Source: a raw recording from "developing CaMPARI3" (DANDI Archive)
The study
CaMPARI is a fluorescent calcium sensor that violet light converts permanently from green to red while calcium is high. Its fluorescence also dims reversibly on binding calcium, the opposite sign to GCaMP. Candidate variants were expressed in mice with viral vectors and compared by two-photon imaging of living visual cortex.

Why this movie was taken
It is one of many recordings made to compare variants. Mouse phpV12-3 (P60, sex not recorded) expresses CaMPARI1 variant 12 after retro-orbital injection of a PHP.N-capsid virus. Imaging is at 950 nm, 150 µm deep by the recording's name, during visual stimulation (type and timing not stored). Left: fluorescence; darker can mean higher calcium. Right: same area, fall below each pixel's 85th percentile in this clip, in noise units, from 1 (black) to 12 (white). Clip 0 to 59.6 s, 150 frames, 0.4 s apart, each averaging 12 raw frames; Gaussian-smoothed in time and space. It is a 172x172 px crop of a 512x512 field, enlarged 2-fold; crop and excerpt were placed using the authors' traces, so not a random sample. No scale. Motion and bleaching are uncorrected; noise, tissue movement, bleaching, stray light and vessel shadows can also appear on the right.

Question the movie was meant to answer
Does this variant's fluorescence change during visual stimulation, and if so where and when?

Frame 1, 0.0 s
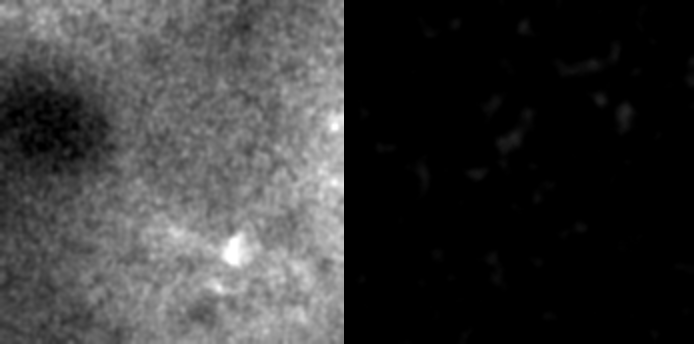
The tissue is the upper cortex of a living mouse, probably layer 2/3 at this depth, where neuronal cell bodies sit in a dense felt of dendrites and axons, the neuropil. PHP.N capsids cross from blood into brain and favour neurons, so many cells should carry the sensor at modest levels. CaMPARI joins a photoconvertible fluorescent protein to calmodulin and a calmodulin-binding peptide. When a neuron fires, voltage-gated channels admit calcium, calmodulin grips the peptide and the green fluorescence dims, recovering as pumps and exchangers clear the calcium. The experiment asks whether visual drive dims variant 12 detectably, and in which structures.

At the start the sensor forms a diffuse haze, probably neuropil with few cell outlines resolved. One compact, very bright body with a fainter streak beside it may be a strongly expressing soma or process, though autofluorescent material is possible. The large dark area is probably a blood vessel or its shadow; its darkness is steady-state and says nothing yet about calcium. The tissue sits near its high-fluorescence baseline: the drop map is almost empty, with only faint, scattered patches that noise could produce. No coordinated calcium rise is evident, and the stimulus state is unknown.

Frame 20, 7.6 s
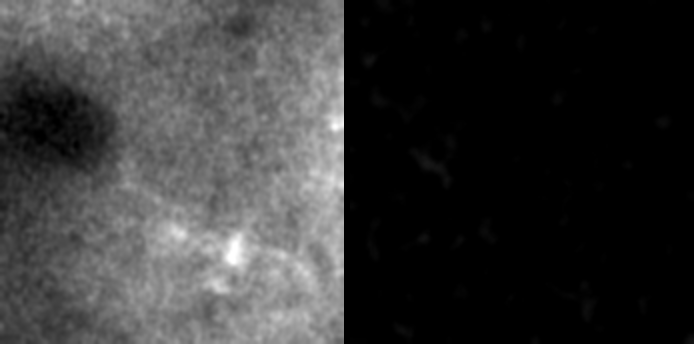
The neurons show no shared calcium rise over these 7.6 s. Variant 12's fluorescence holds close to its upper baseline, and the few weak patches on the drop map change place from one moment to the next, as noise would. If a stimulus was on, it did not drive the neuropil hard enough for this sensor to dim visibly; sparse firing could still be hidden, because a few spikes may dim a modestly expressed sensor by less than the noise.

What does change is probably which slice of tissue is in focus. By 6.4 to 7.6 s a thin process appears between the edge of the dark area and the brightest body, and a curved one shows more clearly beyond it. These are probably neurites, which favours a cellular origin for the earlier streak. Falling calcium could brighten them, but the dark area's margin sharpens and spreads slightly at the same time, so tissue movement fits better. The faint drop beside that margin at 7.6 s is suspect for the same reason.

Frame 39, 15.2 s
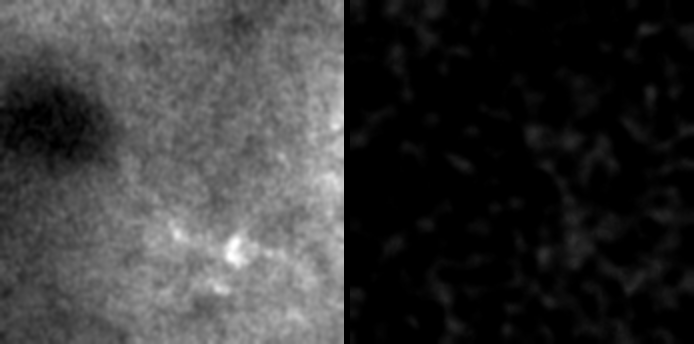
Between 12.8 and 14.0 s the neuropil begins to dim together, the first coordinated change in the clip. The drop map, nearly empty until then, fills with weak patches at 14.0 s that are more numerous by 15.2 s, densest in the tissue above and beyond the brightest body. A calcium rise in many fine axons and dendrites would produce this: calmodulin in each loads with calcium and the sensor dims slightly. No single soma stands out, and the drop is still small. Focus drift or greater absorption by dilating vessels could also dim tissue broadly, and with stimulus timing unknown this cannot yet be called a visual response.

At 8.8 s a thin, round rim appears beside the brightest body, then is only faintly visible. It is probably a soma's cytoplasm around a dimmer nucleus, since CaMPARI is normally kept out of nuclei. Its brief clarity, and the fading of the process near the dark area, again suggest small focus shifts.

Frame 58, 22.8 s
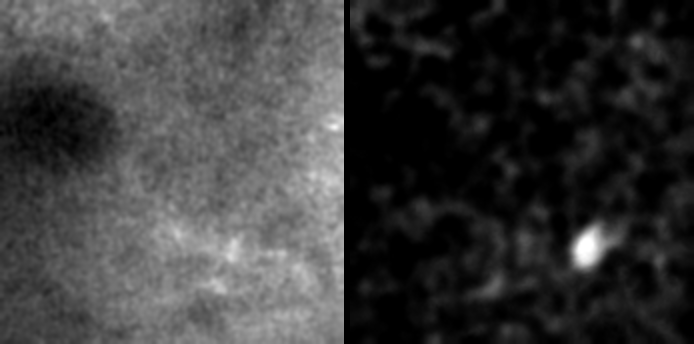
The brightest body loses much of its fluorescence, the first strong local change in the clip. It is still bright at 19.2 s, shows a weak drop at 20.4 s, then dims steeply through 21.6 and 22.8 s, by when it has lost about a tenth of its fluorescence relative to the tissue around it. A fainter drop lies in a short extension beside it. If this is a soma or thick process, a burst of spikes could be loading its sensor with calcium over two to three seconds. The drop far exceeds the surrounding neuropil's, as one active cell would produce.

Focus drift competes, but explains less. The neighbouring streak fades as the fall begins, yet most of its contrast is back by 22.8 s while the body keeps dimming, and the spot beneath the body holds its contrast. A general blur strong enough to dim the body this far would nearly erase both. A depth shift that spares the neighbours remains possible. Recovery without refocusing elsewhere would favour calcium.

The shared neuropil dimming that began near 13 s has not reversed. The tissue had lost about 2% of its fluorescence by 15.2 s, held there briefly, and is about 4% down by 22.8 s. Bleaching alone fits poorly, because the first 12 s were flat; slow drift, more absorption by blood or a sustained weak calcium rise could contribute.

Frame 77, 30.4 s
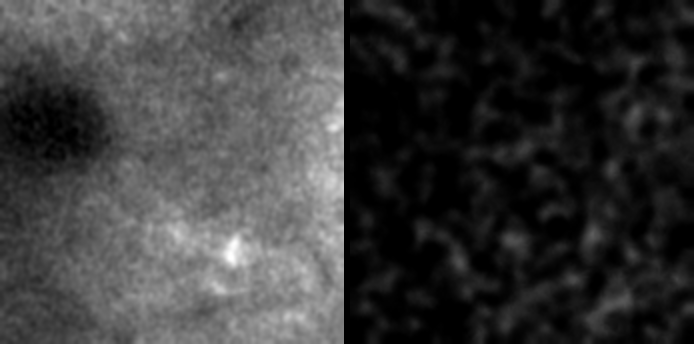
The brightest body regains its fluorescence, completing a reversible dip of about six seconds. The drop is still strong at 24.0 s, weaker at 25.2 s, barely above background at 26.4 s and lost in noise by 28.0 s, after which the body stays bright through 30.4 s. Full recovery rules out bleaching or permanent photoconversion as the main cause. A fall over roughly two seconds and a slower return would suit a burst of spikes, followed by pumps and exchangers clearing calcium and the sensor releasing it.

The test set earlier is not passed cleanly, however. The streak and small spot beside the body also sharpen at 26.4 s, and the dimmed patch changes shape as it fades, as it might if the tissue drifted back into focus. Calcium remains plausible but unproven.

The surrounding neuropil shows only weak, shifting drops, so any activity here was local rather than shared. Without stimulus timing, it cannot be tied to vision.

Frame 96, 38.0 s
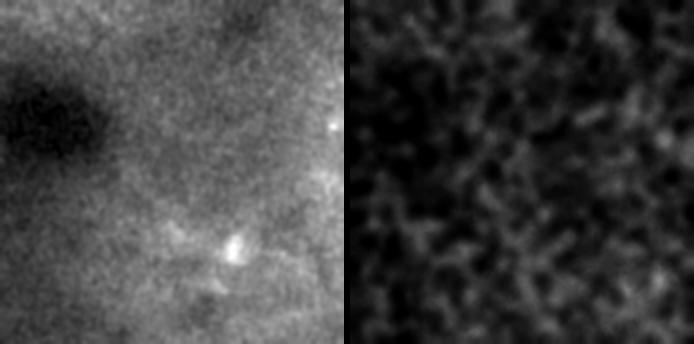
The brightest body holds its regained fluorescence throughout, with no second dip. If its earlier dimming was a calcium transient, the cell has returned to rest; if it was drift, the tissue has stayed near the same focal plane. The body does look slightly broader from 35.6 s, and a small spot near the far edge sharpens by 38.0 s, so small focus shifts probably continue.

In the neuropil just beyond the body, weak drops gather at 35.6 s and remain in roughly that area through 38.0 s, while bright patches visible there at 30.4 s fade. A modest calcium rise in local dendrites and axons could do this, but the individual patches keep changing shape and place, and drift would also remove small bright structures.

By 38.0 s weak drops are more widespread. Low-level activity, slow bleaching and drift all remain possible, and nothing here shows a clear visual response.

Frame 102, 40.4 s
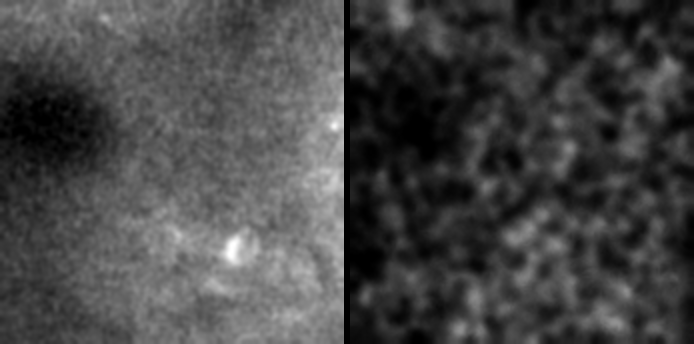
The neuropil around the brightest body dims more broadly over the last second or so, but the tissue is probably changing focus as well. Weak drops build from about 39.2 s and persist through 40.4 s. The clearest cluster lies over the faint streak beside the body, which narrows and fades. A calcium rise in that process and its neighbouring axons and dendrites could produce this gradual, sustained dimming.

Over the same moments, a thin rounded rim emerges against the body, apparently the one glimpsed at 8.8 s, while the curved process beyond becomes harder to follow. Some structures sharpening as others blur is better explained by a small shift in depth. The rim's return also supports a real cell profile there, probably cytoplasm around a dimmer nucleus, with the bright body on its edge rather than forming the whole soma.

The body itself stays bright, so its earlier dip is not repeating. Shared low-level activity remains possible, but no visual response can be assigned.

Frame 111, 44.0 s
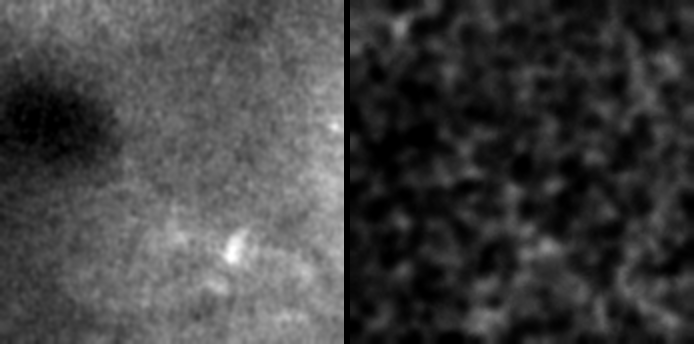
The neuropil regains fluorescence after its broad dimming: weak drops are still widespread through 41.6 s, thin out by 42.4 s and are sparse by 44.0 s. Bleaching cannot explain that return. Calcium clearing from axons and dendrites could, but so could the tissue settling back in depth.

As the neuropil recovers, the brightest body dips slightly. A smooth, weak drop covers it from 42.4 to 43.2 s and is mostly gone by 44.0 s, leaving only a small patch between the body and the streak. A few spikes might do this, with calcium briefly loading the sensor. However, the rim beside the body is lost by 41.6 s, the body is reshaped into a slanted form with a narrow tip, and the small spot near the far edge dims while the dark area's margin shifts. Movement is therefore the likelier cause.

This dip is much weaker than the one at 21 to 26 s, but its coincidence with refocusing makes that earlier event harder to credit to calcium alone.

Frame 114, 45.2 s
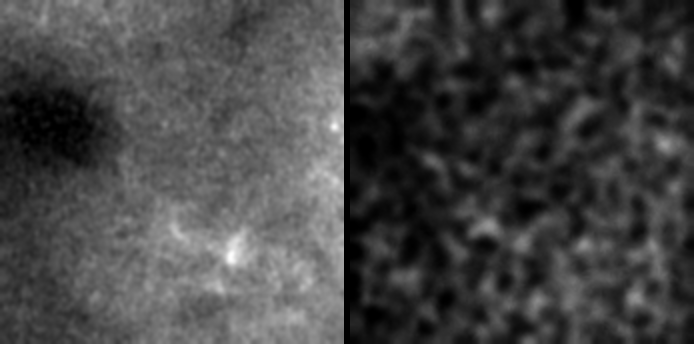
The neuropil starts to dim weakly again, so its recovery at 44.0 s was brief. Drops are sparse through 44.4 s, then spread at 44.8 and 45.2 s, mostly around and beyond the brightest body. A small calcium rise in many axons and dendrites could do this, but the patches stay faint and irregular and no cell outline fills in.

Focus change again fits better. Over the same second, the process between the dark area and the body sharpens from a soft glow into a thin, bent neurite, and a drop appears just beside it, where the blurred glow had been. The small spot near the far edge also brightens, whereas the one beneath the body fades. A shared calcium rise should dim structures without sharpening them.

The body's core also loses about 4% of its fluorescence relative to its surroundings between 44.4 and 45.2 s, a loss too small to stand out on the drop map. A few spikes could do this, but the coincidence with a sharpening neurite makes a shift in depth likelier. A visual response still cannot be assigned.

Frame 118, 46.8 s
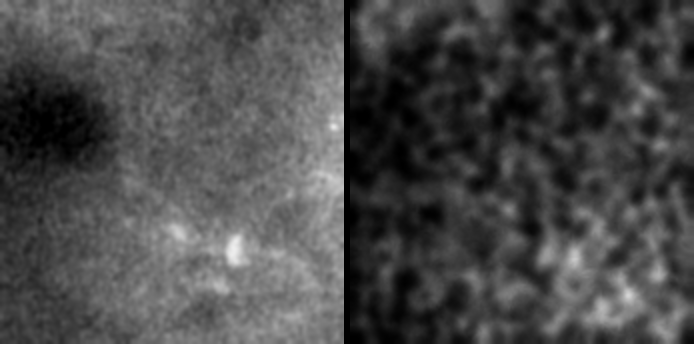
The neuropil beyond and below the brightest body dims progressively, so the weak, widespread drops of 45.2 s become a regional one. They gather there from about 45.6 s and strengthen through 46.8 s, while tissue nearer the dark area dims less. A local calcium rise in axons and dendrites, dimming the sensor over one to two seconds, could produce this loss of about 3%.

A change of depth remains the better explanation. Over the same second, the bent neurite shortens into a small blob, the body contracts from a slanted shape into a compact one, and the spot near the far edge fades. The rounded rim returns around a dim centre, with a thin curved process trailing beyond the body, where brighter, coarser patches had been. The rim also emerged during the dimming near 40 s, which suggests that the tissue revisits a similar depth with dimmer neuropil in view.

The body's own small dip bottoms out at 45.6 s and has mostly recovered by 46.4 s. While the neuropil around it keeps dimming the body brightens, so the regional loss is not simply its cell's activity.

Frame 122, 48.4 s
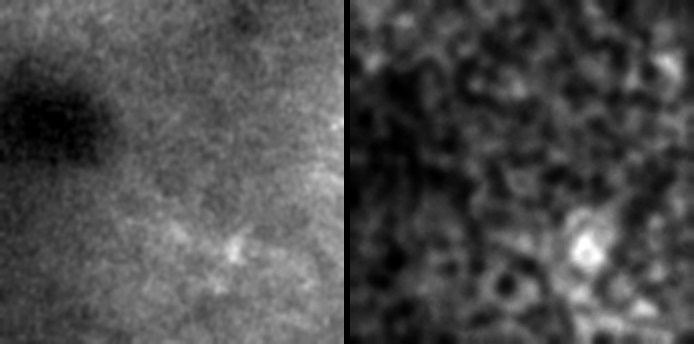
The brightest body dims strongly again, its second large dip. It still matches its surroundings on the drop map at 46.8 s; a weak slanted drop crosses it at 47.2 to 47.6 s, then concentrates over it at 48.0 s and deepens through 48.4 s. By then it has lost about 8% of its fluorescence relative to the tissue around it, somewhat less than in the first dip. Meanwhile, parts of the neuropil just beyond recover, so the strongest loss is local. A spike burst loading one cell's sensor with calcium could do this over one to two seconds. In another recording of this variant, a clearly outlined soma dims by about 11 to 15% for several seconds, so both size and speed are plausible for a neuron.

Depth also shifts. As the body fades it changes from compact to slanted, with a narrow tip, and the neurite fragment, the spot beneath the body and the spot near the far edge all soften slightly. These losses are small, however: the neurite fragment and the spot beneath the body keep most of their contrast, whereas a general blur able to dim the body this much would cost the spot about half of its own. Calcium is therefore the better-supported cause, although a shift acting mainly on the body is not excluded. The arc and slanting tail of the drop beside the body could be an active process or the imprint of structures leaving focus.

Repetition alone does not establish firing, and without stimulus timing neither dip can be assigned to vision.

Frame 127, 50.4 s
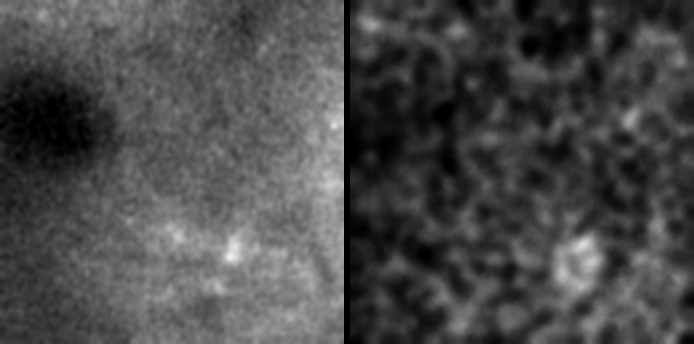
The brightest body begins to recover, and the remaining dimming narrows around it. Its drop stays strong through 48.8 s and weakens by 49.6 s, and by 50.4 s the body has regained over a third of the lost fluorescence. Meanwhile, drops in the surrounding neuropil thin out. A return over several seconds would suit calcium being pumped out of one cell while the sensor releases it.

At 50.0 to 50.4 s the drop looks like a ring around a weaker centre, with the body on its upper edge. Calcium in a soma's cytoplasm around a sensor-poor nucleus could look like this, but the evidence for a ring is weak. Its lower arc, away from the body, is no stronger than the background mottle, which forms similar rings elsewhere. The ring also lies below the body and toward the streak, whereas the rounded rim seen earlier lay on the body's far side, so the two do not outline the same cell. What is secure is the persisting drop over the body itself.

Drift still competes, because the body becomes more compact and upright as it brightens.

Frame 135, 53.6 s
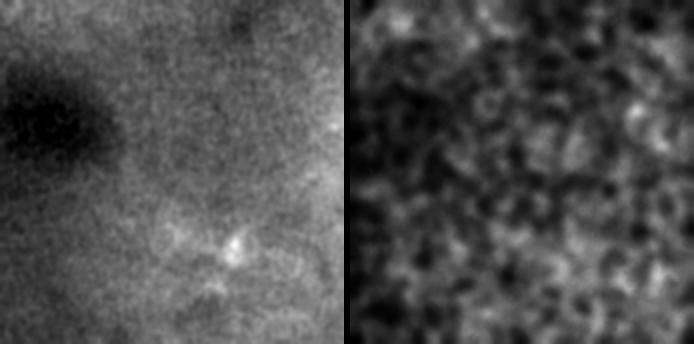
The brightest body returns to baseline relative to its surroundings, ending a dip of about five seconds, similar in length to the first. A drop persists over it at 50.8 to 51.6 s with little change, then clears between 52.0 and 52.8 s. Calcium being pumped out of one cell could produce this, the plateau reflecting continued firing or slow release of calcium by the sensor. CaMPARI1 is known to release calcium slowly [PMC6202339]. The ring-like fringe breaks up by 51.6 s, as mottle would.

A thin process linking the streak to the body sharpens at 51.6 to 52.0 s and then blurs, so depth was probably still shifting as the body recovered.

The timing adds weight to activity. In another recording from this mouse, 20 µm shallower, a separate small structure also dims twice, and measured from the start of each recording its two falls match these within about 0.6 s. A stimulus programme started together with each recording would explain that; drift would have to repeat itself to the second. The stimulus record is missing, so this remains an inference.

By 53.2 to 53.6 s weak, patchy drops spread through the neuropil, mostly below and beyond the body. The tissue is now about 8% dimmer than at the start, so these patches sit on a slow field-wide loss and cannot be tied to vision.

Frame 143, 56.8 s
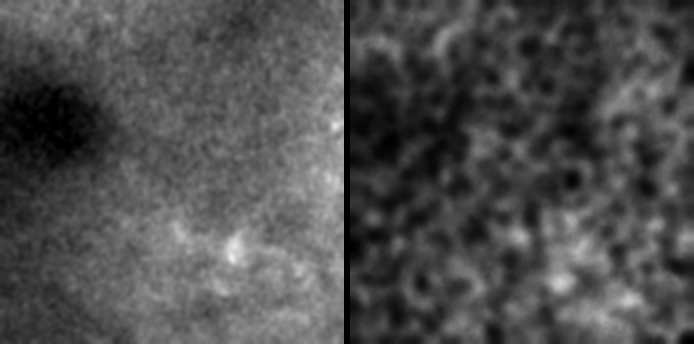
The neuropil's scattered dimming gathers in a region over and just beyond the brightest body. The body itself loses about 4% of its fluorescence relative to its surroundings by 54.4 s and has it back by 56.0 s. The cluster is clear by 54.8 s, and by 56.4 to 56.8 s its firmest part runs from the body to the small spot beneath it. Calcium loading a few neighbouring dendrites or axons could produce a weak local drop lasting about two seconds. The body's loss is less than half that in either large dip.

Movement explains some details better. The spot beneath the body shifts and blurs, and the strongest drop lies beside its present position, roughly where it had been. A faint rounded outline around the streak also fades, leaving another drop, while the body becomes narrower and more upright. These changes probably reflect a shifting focal plane.

Tissue farther away brightens by less than 1% and remains about 8% below its starting fluorescence, so it has not returned to its early baseline. No visual response can be assigned.

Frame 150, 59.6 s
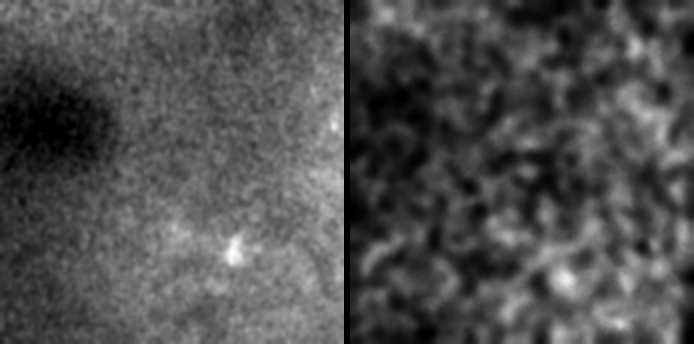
The brightest body dims briefly and weakly, without developing a third large dip. A compact drop sits over it at 58.4 to 58.8 s, with an arch curving toward the streak, then breaks into a faint slanting band by 59.2 s and is lost by 59.6 s. The loss is only 1 to 2% and little above noise. Calcium entering the body and a neighbouring process could do this within a second. However, the body leans into a narrow-tipped shape, and the spot beneath it sharpens at 57.6 s, then blurs as a drop strengthens beside it by 59.6 s. Shifting depth therefore remains likelier.

The neuropil ends about 8% dimmer than it began. Because it held steady for the first 12 s and then fell in steps, with one partial recovery near 44 s, bleaching alone does not explain the loss. The widespread drops at the end largely express it.

Over the minute, the two reversible dips, each lasting about five to seven seconds, are the best candidates for activity. General defocus cannot account for their size, and their match in timing to a second recording from this mouse favours a link to the stimulus programme. A depth shift confined to this spot is not excluded, and without stimulus timing neither dip can be called visually evoked.

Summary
Neurons in upper visual cortex carry CaMPARI1 variant 12. When a neuron fires, calcium enters, calmodulin grips its peptide and the green fluorescence dims, recovering as pumps and exchangers clear the calcium. The neuropil held steady for about 12 s, then lost fluorescence in steps: about 2% by 15 s, 4% by 23 s and 8% by 59.6 s, with a partial recovery near 44 s. The widespread weak drops late in the clip largely express this slow loss.

The clearest changes centred on one bright body, probably part of a soma whose thin rim appeared on its far side (8.8 and 40.4 s). It dimmed from about 20.4 s, by roughly 12% relative to its surroundings, and recovered by about 28 s. It dimmed again from about 47.2 s, by about 8%, and recovered by 52.8 s. Smaller dips of 4 to 5% near 42, 45.5 and 54.4 s came with reshaping or refocusing. Neurites and the rim repeatedly sharpened and blurred, so movement in depth contributed to many details.

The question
The movie answers this partly. Fluorescence does change: the largest reversible drops lie over the bright body at about 20 to 28 s (strongest near 23 s) and 47 to 52 s (strongest near 48.4 s). Recovery excludes bleaching or permanent photoconversion as their main cause. General defocus is also a poor explanation, because the nearby streak and spot kept most of their contrast at both minima. Calcium is the best-supported cause, though a small shift affecting mainly this body is not excluded. In another recording from this mouse, 20 µm shallower, a different structure dimmed twice at the same times after recording began, within about 0.6 s. That suggests both follow a stimulus programme, but stimulus records are needed before calling either dip visually evoked. The neuropil shows no clear transient response. One crop, chosen using the authors' traces, cannot rank this variant.

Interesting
1. The body and rim together resemble a soma with thicker cytoplasm on one side, as one clearly outlined soma in another recording of this variant does. I am moderately confident. The body could still be a sensor aggregate, an autofluorescent lysosome or a crossing process. A depth stack and emission spectrum would tell.

2. The dips began about 26 to 27 s apart and match the second recording's. In a related CaMPARI study, gratings moved in eight directions for 4 s each, with gray between, and some neurons dimmed [PMC9871923]; whether that protocol was used here is unknown. Two events per recording, from excerpts chosen for dips, give moderate confidence. Stimulus timing across all repeats would settle it.

3. The neuropil's stepwise loss began late, so bleaching alone is unlikely. Slow drift, greater absorption by blood or sustained weak calcium could contribute; confidence in any one is low. A calcium-insensitive fluorophore and a plasma dye imaged alongside would separate them.

